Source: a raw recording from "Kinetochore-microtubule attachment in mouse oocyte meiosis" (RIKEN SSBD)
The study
The authors ask how the stability of attachments between kinetochores and spindle microtubules is regulated during meiosis I in mouse oocytes, including the parts played by Aurora B/C kinases and PP2A phosphatase.

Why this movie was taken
It is one of several recordings of oocytes expressing different PP2A regulatory subunits (PR72, B55 or B56), apparently made to compare where they localise. This oocyte expresses PR72 ("B2alpha" in the file name) fused to three mEGFPs (green) and H2B-mCherry, which marks chromosomes (magenta). No drug or other treatment is stated. Left: confocal fluorescence, a maximum projection of 17 planes 1.5 µm apart, so depth is lost. Right: transmitted light, middle plane only. Field about 30 µm, 0.068 µm per pixel; 60 frames about 15 min apart, from 0 to 887 min. The meiotic stage at time 0 is not recorded. Whole-field jumps are probably the microscope re-centring on the chromosomes. Images are smoothed, gamma 0.8, with one fixed contrast per channel, so a weak channel can show mostly background. Bleaching is uncorrected. One frame is missing and black. The recording was not selected for what it shows.

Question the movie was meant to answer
Where is the PR72 fusion relative to the chromosomes, and does its distribution change over the recording?

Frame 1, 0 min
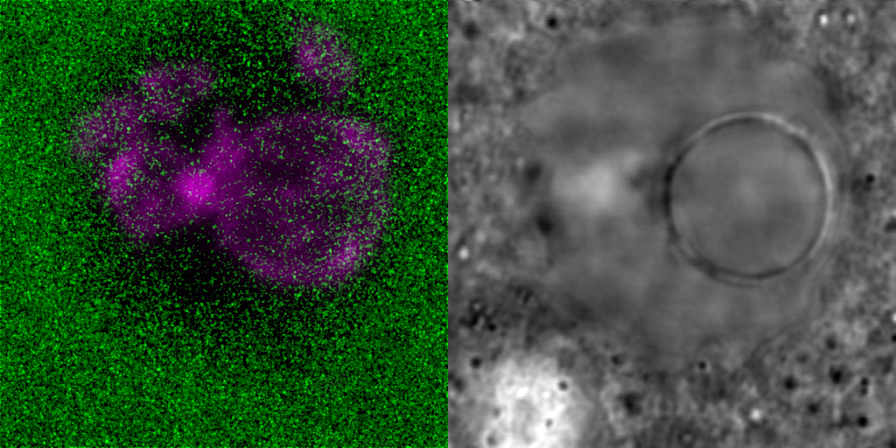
This mouse oocyte is still arrested in prophase I, with its germinal vesicle (the large oocyte nucleus) intact: transmitted light shows smooth nucleoplasm against granular cytoplasm, holding one round nucleolus about 11 µm across. H2B-mCherry shows chromatin that has not yet condensed into separate bivalents. It lies around the nucleolus and in diffuse territories elsewhere in the nucleus, with a bright clump beside the nucleolus that is probably clustered pericentromeric heterochromatin.

On resumption of meiosis, Cdk1 activation normally breaks down the nuclear envelope, the chromosomes condense, and a spindle without centrosomes assembles around them. Kinetochores then attach to microtubules over several hours. Aurora B/C phosphorylation destabilises those attachments, while PP2A opposes it, and PP2A's regulatory subunits help determine where the phosphatase acts. In other work, B56 subunits bring it to kinetochores and centromeres; this recording asks where PR72 goes.

At present PR72-mEGFP is mainly cytoplasmic and depleted from the nucleus, with no focus on the chromatin. The scattered grains look like detector noise, and those over the nucleus may include cytoplasm above or below it in the projection. The intact envelope may limit PR72's access to chromosomes, so breakdown will be the first informative test.

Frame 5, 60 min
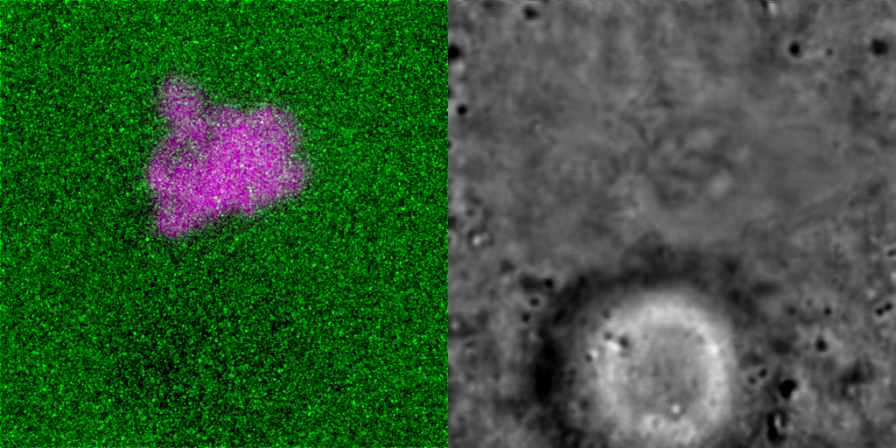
The oocyte has resumed meiosis: germinal vesicle breakdown falls between 30 and 45 min, probably driven by rising Cdk1 activity. Until 30 min the nuclear boundary, nucleolus and PR72 exclusion all persist; by 45 min the boundary and nucleolus are gone and PR72-mEGFP fills the former nuclear space. The envelope was therefore what had kept the fusion out.

H2B-mCherry brightens as the chromatin compacts. At 45 min, chromatin still forms a smaller ring where the nucleolus dissolved, with separate clumps nearby; by 60 min nearly all of it has gathered into one irregular mass about 11 µm across, without resolvable bivalents. Early microtubules or actin may help gather it, but neither is labelled.

Despite this access, PR72 shows no convincing enrichment on chromatin: pale grains there match the surrounding noise. Its signal dips over the large round inclusion, possibly a vacuole or injected oil droplet, which supports a real, diffuse cytoplasmic pool. Kinetochore-sized foci could still be hidden in the noise.

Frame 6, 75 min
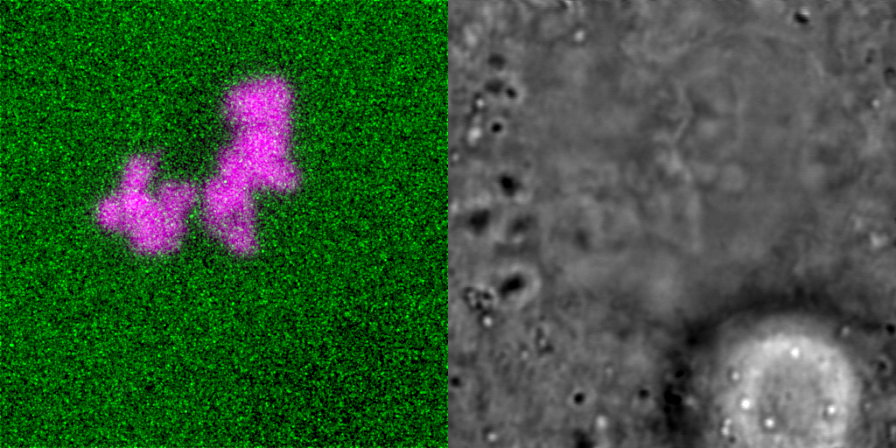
The chromosomes are still condensing and have begun to loosen from their single mass, as expected in early prometaphase I. H2B-mCherry is brighter and sharper-edged, and the chromatin now forms a compact cluster about 7 µm across beside an elongated, lobed one about 12 µm long, with a gap of less than 1 µm between them. The lobes are probably bivalents or small groups starting to stand apart. This is unlikely to be anaphase: only 30 to 45 min have passed since envelope breakdown, whereas mouse oocytes usually need many hours to segregate homologues. Growing microtubules may be pushing the chromosomes outward, but no spindle is marked, and rotation of a mass already divided in depth could also expose the gap.

PR72-mEGFP stays diffuse, with no chromosomal or kinetochore-like enrichment. It looks slightly dimmer between the upper parts of the clusters; whether this is real exclusion is uncertain. The large inclusion still coincides with reduced signal after shifting relative to the chromosomes, supporting the earlier reading of a cytoplasmic pool.

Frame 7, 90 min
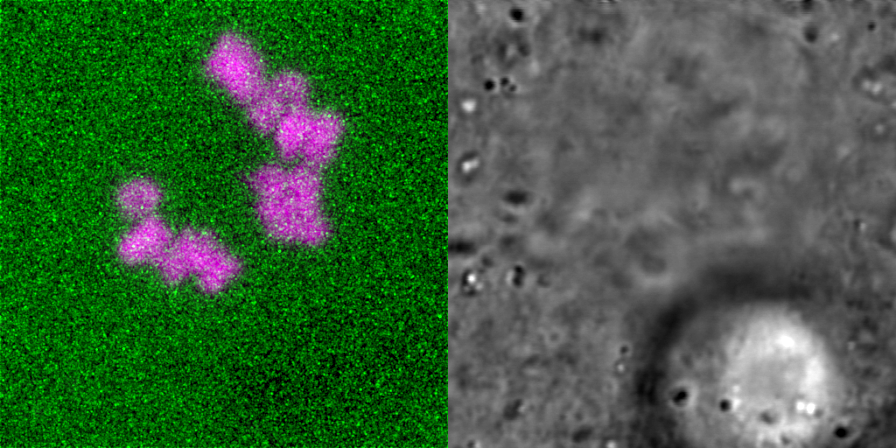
The chromosomes are individualising and spreading apart, as expected in prometaphase I about 45 to 60 min after envelope breakdown. The two clusters have opened into chains of lobes along an open arc, stretching the H2B-mCherry array from about 14 to 17 µm and widening the gap between groups to 2 to 3 µm. One round body about 3 µm across is probably a single bivalent, but fewer lobes than the 20 bivalents of a mouse oocyte can be told apart, so most still overlap. This wider dispersal makes rotation alone a poorer explanation for the earlier gap.

The chromosome-free centre, about 6 µm wide, fits other work in mouse oocytes, where a growing microtubule ball carries chromosomes outward onto its surface before they form a belt around the early spindle. Here the microtubules are unseen.

PR72-mEGFP still shows no chromosomal or kinetochore-like foci. It may be slightly dimmer inside the arc, perhaps partly excluded by an assembling spindle, but this is close to noise.

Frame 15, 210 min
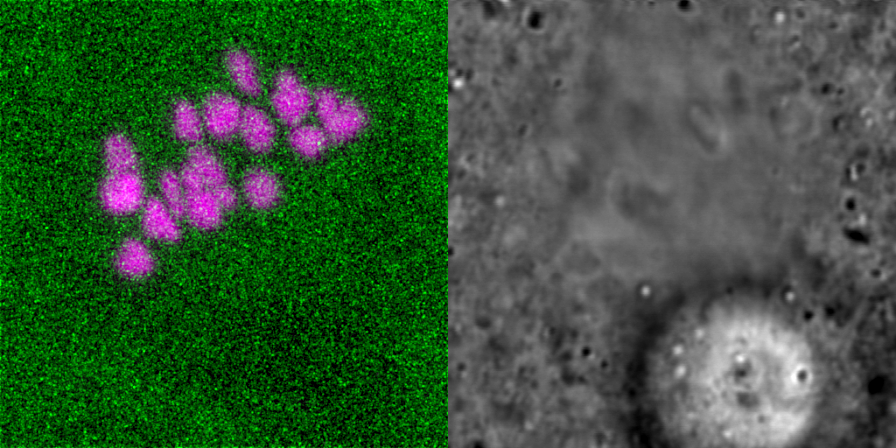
The bivalents have individualised and are drawing into a loose band, as can happen when a spindle becomes bipolar and kinetochores gain opposing attachments, about 3 h after envelope breakdown. The H2B-mCherry chains broke up between 105 and 135 min into at least 16 bodies, approaching the expected 20 bivalents. They dispersed most widely at 135 min, over about 23 by 19 µm, consistent with outward pushing by an unseen microtubule ball.

By 165 min many bivalents had elongated in parallel; by 210 min they form a double-rowed band about 19 by 10 µm, with several long axes lying across it. This suggests poleward pulling along a spindle axis crossing the band. A chromosome belt turning toward edge-on would narrow in projection in the same way, so congression is not established. Alignment is incomplete, so this remains prometaphase, and homologues show no segregation.

PR72-mEGFP stays diffuse, without chromosomal or kinetochore-like foci, even now that separate bivalents make local enrichment easier to spot. Weak recruitment could still be lost in the noise.

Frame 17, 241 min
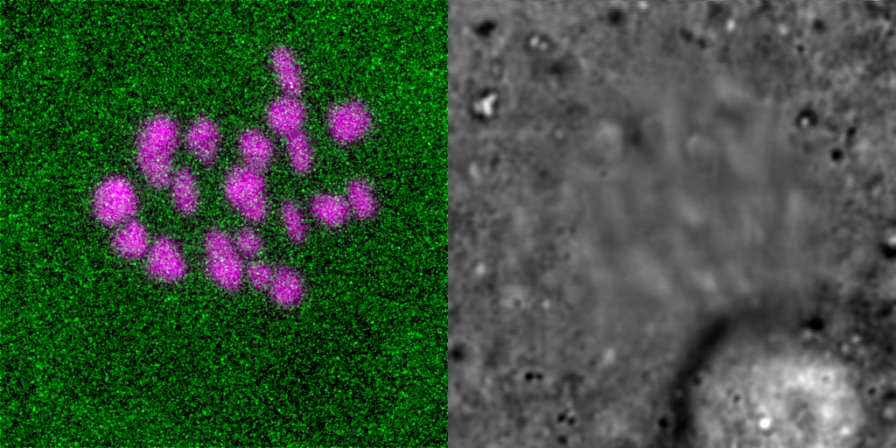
The bivalents remain in prometaphase, about 3.5 h after envelope breakdown, and have not settled onto a metaphase plate. By 226 min the double-rowed band had loosened, and by 241 min the H2B-mCherry array covers about 19 by 18 µm, with around 19 bodies distinguishable. The 210 min band was therefore transient, or partly a matter of viewing angle.

Many bivalents still share roughly one long axis, and faint parallel streaks run the same way through the granule-poor zone in transmitted light. Together these suggest an unseen spindle excluding organelles and pulling homologous kinetochores toward opposite poles, although the streaks may simply be the bivalents. Continued repositioning would fit weak or frequently corrected attachments, but spindle rotation or tilt could also widen the projection; rounder bodies may be bivalents seen end-on.

PR72-mEGFP remains diffuse, with no reproducible foci on even the well-isolated bivalents.

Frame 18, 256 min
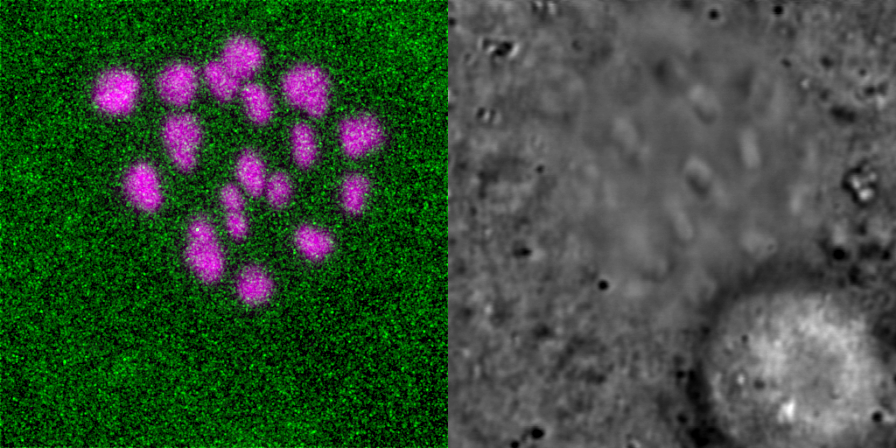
The bivalents are still moving without congressing, about 3 h 40 min after envelope breakdown, so the oocyte remains in prometaphase. The H2B-mCherry array keeps nearly the same footprint, about 19 by 18 µm, but its members have rearranged into a looser scatter of roughly 17 to 19 bodies. Individual bivalents cannot be followed reliably across the 15 min gap, and drift or rotation of the whole array could account for part of the change. Many still share a long axis, which fits homologous kinetochores being pulled toward opposite sides of an unseen spindle. The lack of a plate suggests that their pulling forces are not yet balanced.

In transmitted light, several of the earlier streaks now resolve into short bodies coinciding with individual bivalents, so they should not count as separate evidence for spindle fibres. The granule-poor zone still fits organelle exclusion by a spindle.

PR72-mEGFP remains diffuse; one tiny speck on a bivalent, absent elsewhere, is probably noise.

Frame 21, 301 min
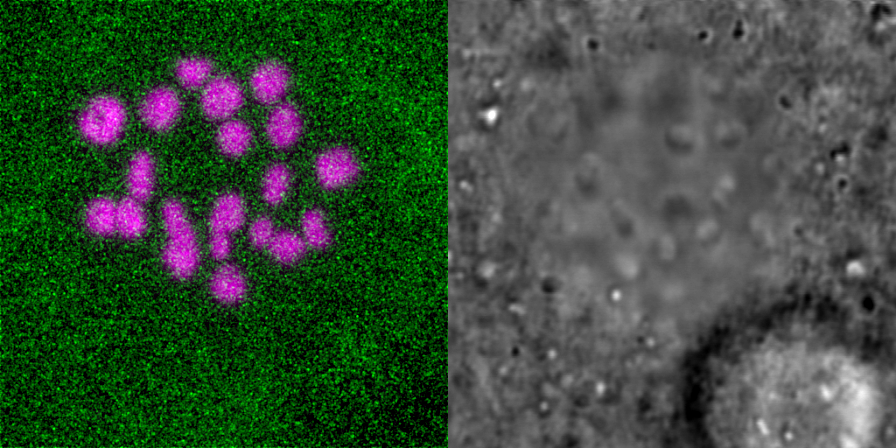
The bivalents are still separate and unsegregated about 4 h 20 min after envelope breakdown, but the array now seems to be viewed more nearly along its spindle axis. By 286 min many of the elongated bodies had become rounder, especially in one half of the array, as expected when stretched bivalents are seen end-on; transmitted light also shows more round dimples than elongated bodies. Several in the other half remain elongated, so any tilt is partial or their orientations differ.

H2B-mCherry resolves about 20 bodies over about 19 by 17 µm, matching the expected 20 bivalents, though overlaps make the count approximate. A metaphase plate seen obliquely or face-on could look similarly scattered, so the 256 min inference of unbalanced forces was too strong. Continued prometaphase repositioning is equally possible.

PR72-mEGFP is no longer uniform. It is now roughly 15% brighter in the cytoplasm just outside the array than between the bivalents, whereas the two matched from 120 to 210 min. This probably means that the spindle partly excludes it while organelle-rich cytoplasm gathers around; the endoplasmic reticulum is known to form a dense ring around the mouse meiosis I spindle [PMC3637269]. The few specks on bivalents at 271 min do not persist or pair across homologues, so they do not support kinetochore recruitment.

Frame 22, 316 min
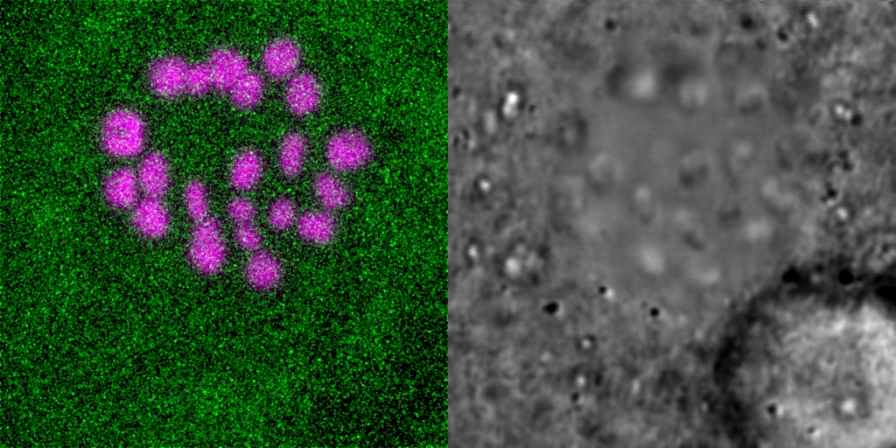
The bivalents are rearranging within an almost unchanged footprint of about 18 by 17 µm, roughly 4 h 30 min after envelope breakdown. Apart from a drift shared with the large inclusion, several moved outward by up to about 2 µm and now line one side of the array, leaving a chromosome-free space about 7 by 5 µm. The rest still fill the opposite half, where a few remain elongated. This partial ring could be a belt of bivalents around the spindle, seen near its axis, with the unseen microtubule bundle occupying the gap. In other work on mouse oocytes, such a belt forms in prometaphase. An obliquely viewed, unfinished metaphase plate would look similar.

H2B-mCherry still resolves about 20 bodies. Two small ones have come apart from a larger neighbour, but with no coordinated separation elsewhere this is local stretching or lost overlap, not anaphase.

PR72-mEGFP stays a little dimmer between the bivalents than in the cytoplasm just outside the array, by roughly a tenth, consistent with weak spindle exclusion. There are still no reproducible kinetochore-like foci.

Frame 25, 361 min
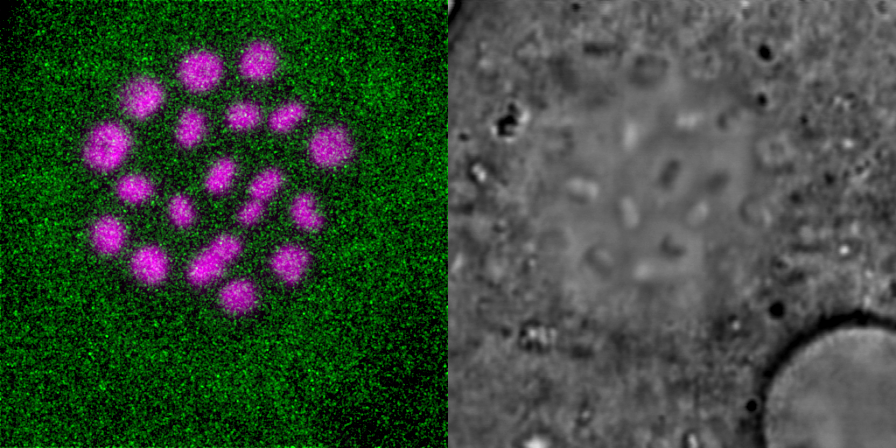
The bivalents have closed the gap and spread into an evenly spaced disc about 18 µm across, roughly 5 h 20 min after envelope breakdown. By 331 min one or more had moved inward from the crowded side of the ring, and by 361 min bivalents occupy the whole interior. The largest H2B-mCherry bodies still lie at the rim, while smaller ones sit inside.

In mouse oocytes, a prometaphase belt is known to fill in this way as a metaphase plate forms. A plate seen nearly along the spindle axis is now my favoured reading: most bivalents are also visible in the single transmitted-light plane, suggesting a shallow layer, and they no longer share a long axis. Without depth or a spindle marker, this remains an inference. The 316 min gap was therefore temporary, which weakens the idea of a stable microtubule core there.

About 20 bodies remain; touching pairs show no coordinated separation, so anaphase has not begun. PR72-mEGFP shows no kinetochore-like foci, but its perispindle contrast has strengthened: it is about 25% brighter in a shell just outside the disc than between the bivalents, all the way round where the shell can be read. Growing spindle exclusion and organelle gathering would both produce this.

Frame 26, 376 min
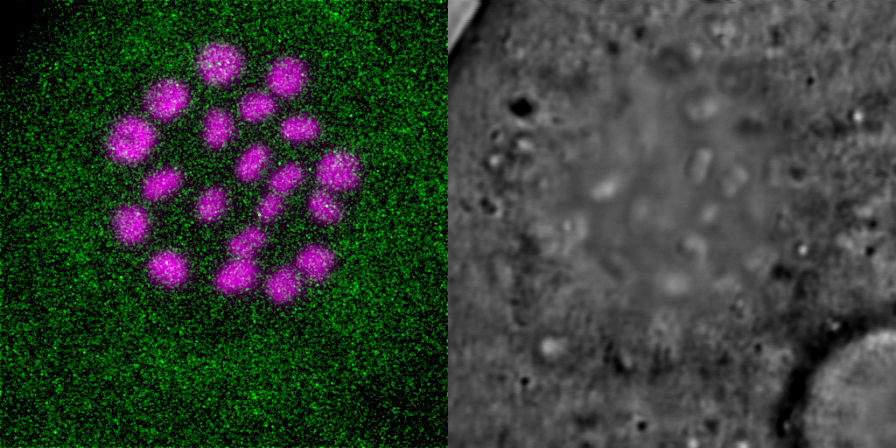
The bivalents now largely hold their places, as expected for a plate whose kinetochores are held by more balanced microtubule pulling. This fits metaphase I, about 5 h 35 min after envelope breakdown. Each of the 20 H2B-mCherry bodies can be matched to its predecessor. After subtracting a drift shared with the inclusion and the nearby cell edge, about two thirds moved less than 1 µm, much as in the previous step, so the settling began before this interval. A few rim bivalents moved 1 to 2 µm, mostly closer to their neighbours, and the disc narrowed slightly to about 17 to 18 µm. Slight tilting could contribute to both.

The touching pair near the rim still adjoins, and counting it as two bivalents gives the expected 20, so it is not homologues separating. The disc roughly keeps its distance from the cortex, so there is no clear spindle migration.

PR72-mEGFP fades beyond the cell edge, supporting genuine cytoplasmic signal. It is now nearly 30% brighter in the granular cytoplasm around the disc than between the bivalents, but isolated specks on bivalents show no repeatable kinetochore pattern.

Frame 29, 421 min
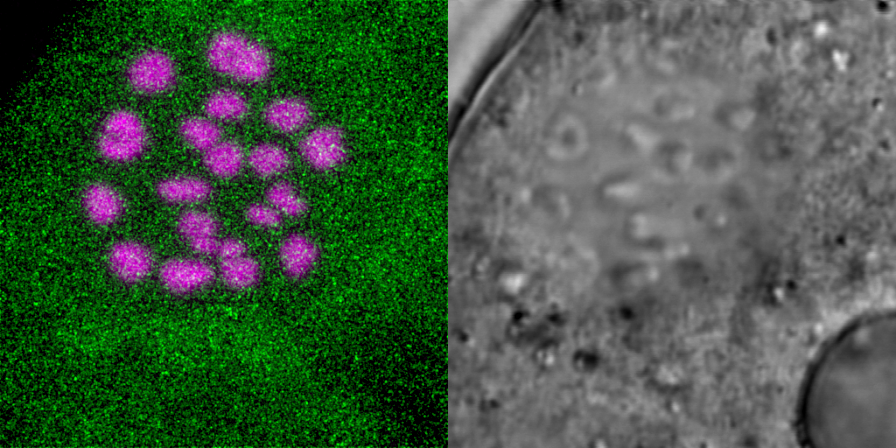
The chromosomes are coming closer to the cell surface about 6 h 20 min after envelope breakdown, while homologues stay joined. The cortex lies about 5 µm from the nearest rim bivalent, down from 8 to 9 µm, with most of the approach made by 406 min. This could be the start of spindle migration, which in mouse oocytes is actin-driven and leads to polar body extrusion. The large inclusion also changed focus, so the imaged depth has shifted; the narrower section could reflect movement along the viewing axis or simple refocusing.

H2B-mCherry still shows about 20 bodies in a disc about 18 µm wide. Most bivalents still move less than about 1 µm per step, with slow shuffling among the inner ones, and two rim ones now overlap. One inner bivalent stretched, without coordinated separation.

PR72-mEGFP brightens by about half throughout the cytoplasm in a single step, while transmitted light also brightens and H2B-mCherry does not. That is too abrupt for synthesis and probably reflects illumination, perhaps with the new depth. Its pattern is the informative part: PR72 remains dimmer among the bivalents than in the granular cytoplasm around the array, consistent with partial spindle exclusion, and specks on bivalents form no kinetochore-like pairs.

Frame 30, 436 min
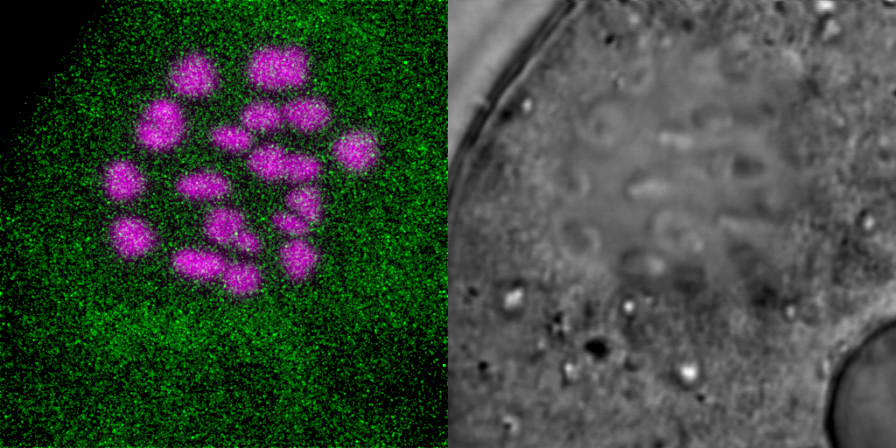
The whole chromosome array has turned as a unit about 6 h 40 min after envelope breakdown, with homologues still joined. After the drift shared with the inclusion and cell edge is subtracted, bivalents on opposite rims move in opposite directions around a common centre, roughly 10 degrees in 15 min. The inclusion does not turn with them, so the unseen spindle is probably rotating about an axis near the line of sight, perhaps pushed by cytoplasmic actin or flow. Coherent turning supports bivalents tied into one structure, and some earlier "rearrangement" may have been rotation.

Superimposed on this, a few bivalents shifted by 1 to 2 µm: two inner ones now touch, and others crowd one side. H2B-mCherry still gives about 20 bodies over roughly 19 by 17 µm, without coordinated separation. The cortex stays 5 to 6 µm from the nearest rim bivalent, so the approach suggested at 421 min has paused and migration is less certain.

PR72-mEGFP remains dimmer among the bivalents than in nearby cytoplasm. Its brightest zone is a band of dense, granular cytoplasm beside the array on the side away from the cortex, as expected if PR72 lies with material packed around the spindle. There are no paired kinetochore foci.

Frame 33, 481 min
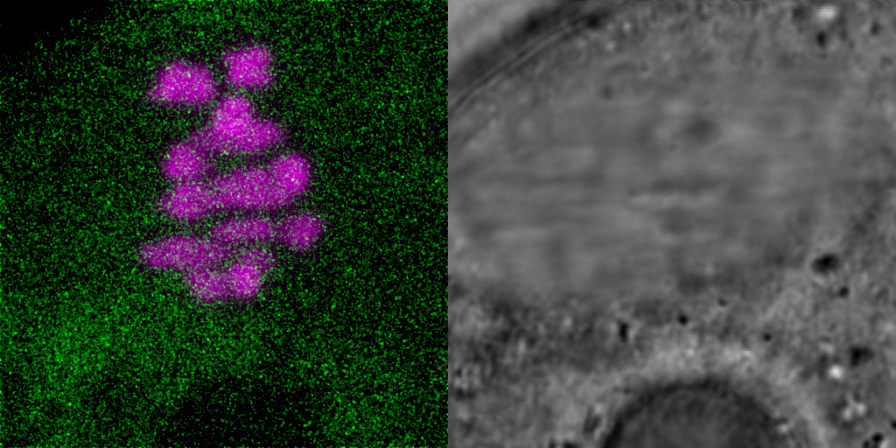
The spindle has swung toward side view, about 7 h 25 min after envelope breakdown, with homologues still joined. H2B-mCherry narrows from about 19 to 13 µm across, mostly by 466 min, while its length stays near 17 µm. The bivalents now overlap and many lie lengthwise across the band, as expected if opposite poles stretch them. In transmitted light, a granule-poor zone at least 25 µm long runs along that same axis with parallel streaks extending past the chromosomes, probably microtubule bundles excluding organelles.

This strengthens the 361 min reading of a plate seen along its axis, but the band's width means alignment is incomplete or the spindle is still tilted. The cortex changed angle and the inclusion shifted relative to the array, so the whole oocyte may have rolled. Migration remains unproven.

PR72-mEGFP is dimmer throughout the spindle region than in the cytoplasm beside it, making partial exclusion more convincing; no foci mark the bivalents' ends.

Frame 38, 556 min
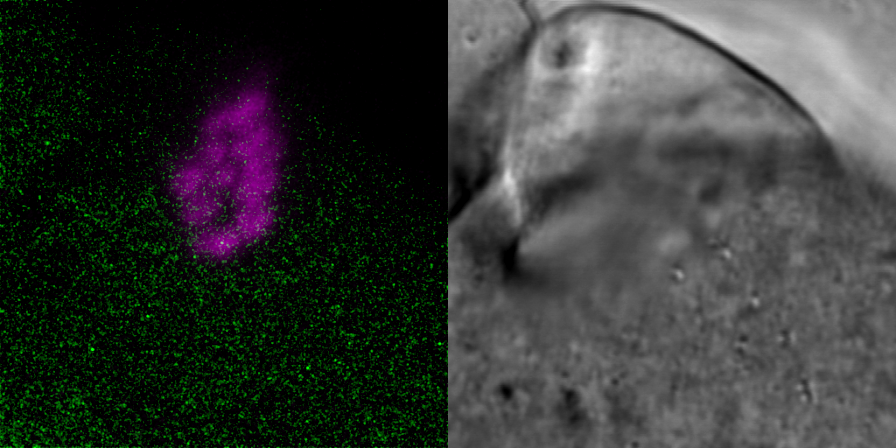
The oocyte has probably entered anaphase I and begun forming its first polar body, about 8.5 h after envelope breakdown, although separation itself was not caught: the one recording gap, at 541 min, falls just before. Through 526 min homologues remain joined: stretched bivalents overlap in a band about 17 µm long, lying across the streaked, granule-poor spindle zone. The array and neighbouring cortex turn the same way, though not equally, so cell rolling probably contributes.

By 556 min individual bivalents have given way to one compact, ring-like H2B-mCherry mass about 12 by 7 µm, covering roughly half the area of the 526 min band. Transmitted light shows a smooth, rounded cap beside a deep fold, probably a polar body and its furrow, with chromatin lying across their apparent boundary. The mass is most simply one segregated set, its partner lying outside the imaged volume. Three companion oocytes in this dataset collapse into a similar compact or net-like mass as their bivalents disappear, whereas one that stays in meiosis I never does. The mass is blurred and dim, probably because it is near the edge of the imaged volume, but defocus would not by itself shrink it.

PR72-mEGFP looks weaker throughout and especially sparse in the cap, which could reflect the altered depth. It still shows no paired kinetochore foci.

